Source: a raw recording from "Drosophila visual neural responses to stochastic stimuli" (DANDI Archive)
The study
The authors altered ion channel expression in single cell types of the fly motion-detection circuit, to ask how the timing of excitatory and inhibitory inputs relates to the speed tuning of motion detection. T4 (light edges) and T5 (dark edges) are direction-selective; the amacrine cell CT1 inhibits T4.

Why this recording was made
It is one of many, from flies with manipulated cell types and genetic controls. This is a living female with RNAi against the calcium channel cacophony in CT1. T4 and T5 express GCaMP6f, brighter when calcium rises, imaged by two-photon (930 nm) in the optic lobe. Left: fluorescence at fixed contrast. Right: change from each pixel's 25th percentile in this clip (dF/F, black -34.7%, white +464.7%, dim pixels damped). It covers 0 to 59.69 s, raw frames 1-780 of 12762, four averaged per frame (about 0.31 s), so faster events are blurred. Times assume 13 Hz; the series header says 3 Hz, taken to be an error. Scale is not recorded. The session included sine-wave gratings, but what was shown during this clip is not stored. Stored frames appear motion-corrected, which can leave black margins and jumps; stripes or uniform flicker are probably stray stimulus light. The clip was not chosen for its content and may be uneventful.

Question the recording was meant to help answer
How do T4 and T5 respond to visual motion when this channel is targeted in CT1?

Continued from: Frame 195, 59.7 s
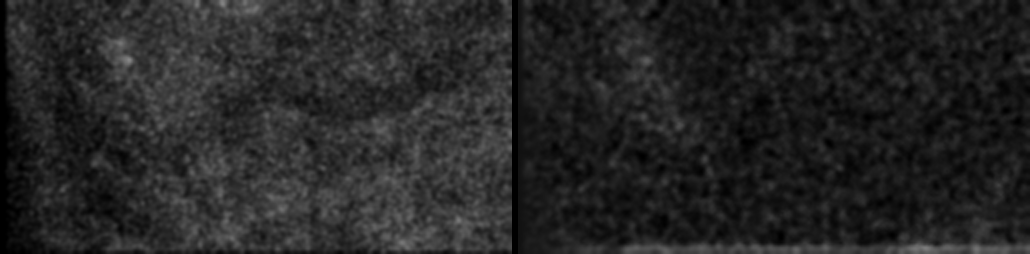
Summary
T4 and T5 compute motion direction by comparing excitation and inhibition from neighbouring visual columns. CT1's columnar terminals inhibit T4 and also contact T5, so reducing cacophony should weaken calcium-triggered transmitter release there. GCaMP6f reports calcium in both T4 and T5.

The population was quiet at about 5–8, 29–32 and 52–56 s. Between these rests it made four ordered sweeps of calcium through fixed tissue, at 11.4–13.8, 23.7–26.2, 32.9–35.4 and 45.2–47.7 s. The first two ran toward the strip's far end; the last two ran back, in a parallel band about a fifth of the imaged height away. A band beside the neuropil lit only in the first and third sweeps, in opposite order. Other flies, three genetic controls among them, responded at the same four times with the same change of band, so a shared visual stimulus drives the sweeps. The best reading is a bright and then a dark edge moving one way, followed by the same pair moving back. The background rose and fell with them, probably as stray display light. Tissue shifted by only about 1% of the imaged width, so movement plays a minor part, although depth changes were not measured. A hooked process lit at 9.2, 33.2 and 57.5 s, as the background began to rise.

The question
Partly. With cacophony targeted in CT1, T4/T5 tissue still responds in retinotopic order, and opposite directions still use separate, probably neighbouring lobula plate layers, as in controls (layers known from PMC5582866). Direction selectivity is therefore not obviously lost. Local responses halve in about 0.3–0.4 s in three knockdown flies and 0.3–0.5 s in three controls; with clipped signals, four-frame averages and unmatched planes, that cannot exclude an effect. The stimulus is inferred, only one apparent sweep speed occurs and knockdown strength is unknown, so the movie says nothing about speed tuning. Gratings at several timed speeds in matched flies are needed.

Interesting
First, two parallel bands, about 20–25% of the imaged height apart, are used by sweeps of opposite direction. They are probably the front-to-back and back-to-front layers; which is which is unknown. Confidence is high that direction selects the band, moderate for the layer names. Labelling layer-specific T4/T5 subtypes would settle it.

Second, the side band reached about 180–240% dF/F in the first and third sweeps but stayed below 60% in the other two. T4 dendrites in the medulla answering bright edges would explain this. Confidence is moderate. T4-only and T5-only drivers, with the stimulus log, would test it.

Third, a spot at the end of the third sweep stayed above 300% for about two seconds, although the strip cleared within a fraction of a second. Sustained input to a few cells is possible, and since the spot did not drift away, refocusing is less likely. Confidence is low to moderate. A calcium-insensitive red marker would exclude a depth change.

